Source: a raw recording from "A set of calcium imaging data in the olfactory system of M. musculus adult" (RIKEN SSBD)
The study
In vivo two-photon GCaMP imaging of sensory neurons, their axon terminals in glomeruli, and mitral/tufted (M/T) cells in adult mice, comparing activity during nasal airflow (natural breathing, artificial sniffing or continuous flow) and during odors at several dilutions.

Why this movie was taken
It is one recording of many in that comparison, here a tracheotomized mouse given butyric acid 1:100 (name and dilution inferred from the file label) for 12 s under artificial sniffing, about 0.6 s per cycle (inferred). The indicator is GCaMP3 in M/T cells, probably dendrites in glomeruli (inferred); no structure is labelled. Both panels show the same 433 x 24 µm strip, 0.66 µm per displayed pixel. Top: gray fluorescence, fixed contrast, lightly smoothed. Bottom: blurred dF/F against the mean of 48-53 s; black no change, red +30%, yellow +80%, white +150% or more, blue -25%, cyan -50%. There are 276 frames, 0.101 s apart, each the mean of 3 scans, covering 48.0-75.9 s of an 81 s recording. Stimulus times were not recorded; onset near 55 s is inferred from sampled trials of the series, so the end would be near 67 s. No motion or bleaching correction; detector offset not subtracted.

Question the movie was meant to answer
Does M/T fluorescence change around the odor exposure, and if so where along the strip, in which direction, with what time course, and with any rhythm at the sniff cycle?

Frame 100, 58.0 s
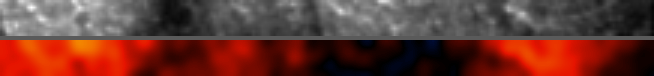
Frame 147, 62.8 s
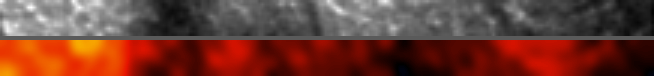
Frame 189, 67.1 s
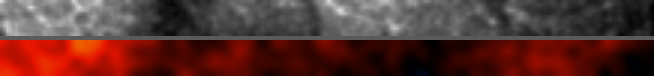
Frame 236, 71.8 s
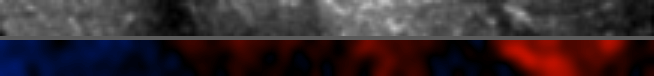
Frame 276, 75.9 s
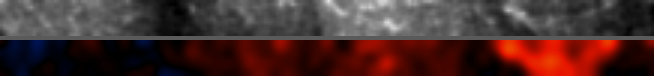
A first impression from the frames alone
The glomerulus that responds first and strongest falls silent after odor, then resumes growing sniff-locked pulses. Seen: calcium returns to baseline by about 67.6 s. Only a resting-size ripple remains until about 69 s (67.9 and 68.7 s near or below the mean). Pulses then grow over about five sniffs and hold near +30% to the end, in the same V-shaped footprint as the odor response (71.0, 73.5, 75.9 s). Simple washout should decline steadily, without a gap and regrowth. My guess is that this glomerulus gets the most sensitive receptor: its axons are desensitized at offset, then recover while traces of acid still arrive. The less sensitive first territory would then show no return. Airflow gain raised by the odor, or release from inhibition, remain possible. The notes say three other trials repeat the gap and return.

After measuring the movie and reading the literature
Smell unit pauses after odor, then restarts
In 4 of 4 repeats at one place in the mouse smell centre, the patch that reacted first to butyric acid returned to its resting level when the odor ended, stayed there for about one to two seconds, and then pulsed more and more strongly with each artificial sniff, for a reason these movies cannot show.

First, what could not be tested. There is no odor trace, blank-air trial, dilution series, no-sniff trial or sensory-axon movie of this protocol, so the cause of the return is open. All four trials come from one field of view.

What is seen, in 4 of 4 trials: butyric acid drives two territories of presumed mitral and tufted cell dendrites, one at each end of the strip. The far one reacts about a frame earlier, then adapts within seconds; the near one keeps pulsing. When odor ends near 67.1 s, both fall to or below rest. The far territory stays at rest until 68.7-69.0 s and clearly exceeds every pre-odor cycle mean from 69.15-70.06 s. Its sniff-locked amplitude grows from about resting size to that of the last sniffs in odor. The return fills the odor footprint and little else. It is a pause at resting level, not silence, since a ripple remains. Motion, saturation, repeated frames, averaging and the choice of excerpt do not explain it, although we cannot see before 48 s or after 75.9 s.

Timing within the sniff is the one new clue, and it is weaker than it first looked. After odor the far pulse lies between its resting phase and its strong-odor phase in 4 of 4. But a territory that does not return also shifts the same way, by 8-25 degrees, leaving 17-40 degrees that belong to far alone. This favours a weak odor drive over a louder airflow response without settling it.

I lean, at about 48%, to leftover acid acting on a sensitive input that needs one to two seconds to recover. A review predicts very transient responses in the most sensitive glomeruli and shows such recovery in a sensory neuron; incomplete clearance is an accepted cause of small transients just after odor. Against it, the near territory is suppressed more fully and longer, far never fell silent in odor, and the return hardly declines. Rebound from inhibition and a second puff from the tubing both remain possible.

The nearest paper opened, PMC13066794, reports OFF responses in such glomeruli, largely in others than those the odor excites. What is left as new is a pause and sniff-by-sniff regrowth in an odor-excited territory. The source paper could not be found and may plot it. I call this a new case of a known kind.

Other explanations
1. Circuit rebound or release from inhibition in M/T cells, about 25%. For: the signal is postsynaptic; OFF responses in M/T glomeruli are known and attributed to release of inhibition (PMC13066794); near is suppressed at the same time. Against: there ON and OFF groups are nearly mutually exclusive, here the same territory does both in 4 of 4; rhythmic sniff-locked input is still needed.
2. A second release of odor from tubing, valve or nasal mucus near 69 s, about 14%. For: start is similar in 4 of 4 (68.7-69.0 s). The tighter 68.91-68.95 s of a check came from common bin edges and is withdrawn. Against: nothing in near or t2, which may be too insensitive. Not excluded.
3. Raised airflow gain after odor, about 11%. For: sniff-locked; part of the phase shift is shared by other territories. Against: far's extra phase shift in 4 of 4; middle ripple changes only from 0.050 to about 0.06. A mixture of a fixed ripple and an amplified one could still shift phase.
4. Motion, focus, bleaching, scaling, averaging or excerpting, about 2%. The baseline choice sets zero but cannot make a ripple grow in one patch. Averaging 3 scans and a 4 µm blur cannot create a 1-2 s gap or the footprint. The excerpt hides the time before 48 s and after 75.9 s, so slow spontaneous episodes of this territory outside it are not excluded; none occurs in the 7 s before odor in 4 of 4.

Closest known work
Nearest: PMC13066794 (opened). M/T glomeruli in awake mice show persistent OFF responses after a 5 s odor. Same: post-odor activity in M/T glomeruli. Differs: OFF is anticorrelated with ON and mostly in other glomeruli. Left as new: an odor-excited territory that pauses and then regrows sniff by sniff.
PMC8369031 (opened): review; predicts very transient or silent responses of the most sensitive glomeruli, shows a sensitive neuron attenuated at 2 s and recovered in 4 s, but also says bulb imaging finds less adaptation than predicted. Differs: no post-odor return in the passages read.
PMC6597857 (opened): artificial inhalation, M/T imaging; small transients right after odor put down to incomplete clearance. Differs: no growing train.
PMC11908152 (opened): sensitive M/T glomeruli are more often non-monotonic, explained by inhibition. Differs: concentration series.
PMC4585128 (opened): peripheral habituation lasting minutes after 30 s odor. Differs: slower.
PMC7198493 (opened): sensory neurons lacking OMP silenced by depolarization, recovering in seconds. Differs: mutant cells.
PMC6397952 (opened): M/T cells signalling concentration decreases. Differs: spikes per sniff.
PMC3578271 (opened): OFF responses in juxtaglomerular cells. Differs: separate cells.
PMC9352350 (opened): some glomeruli 100-1000 times more sensitive to acids than to related aldehydes or esters. Differs: no washout in the passages read.
Patterson 2013 odor afterimage: cited in PMC13066794, searched for, not available.

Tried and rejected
The gray panel inflates the return to about +50-60% because a black point is subtracted, so the color panel was decoded. Shift, saturation and duplicate frames were rejected as causes. 'Strongest' was rejected for whole regions and, in trial 22, for the core. The 0.04 s agreement of start times was rejected as a bin-edge effect after an unbinned fit. The claim that phase is already shifted at 69.0 s was dropped; a clean gap window supports a shift in 3 of 4. A far-specific phase shift was narrowed, as t2 and partly near shift too. 'Silent' was narrowed to 'at the resting level'. The phases of the tiny near ripple right after odor are unreliable and were not used.

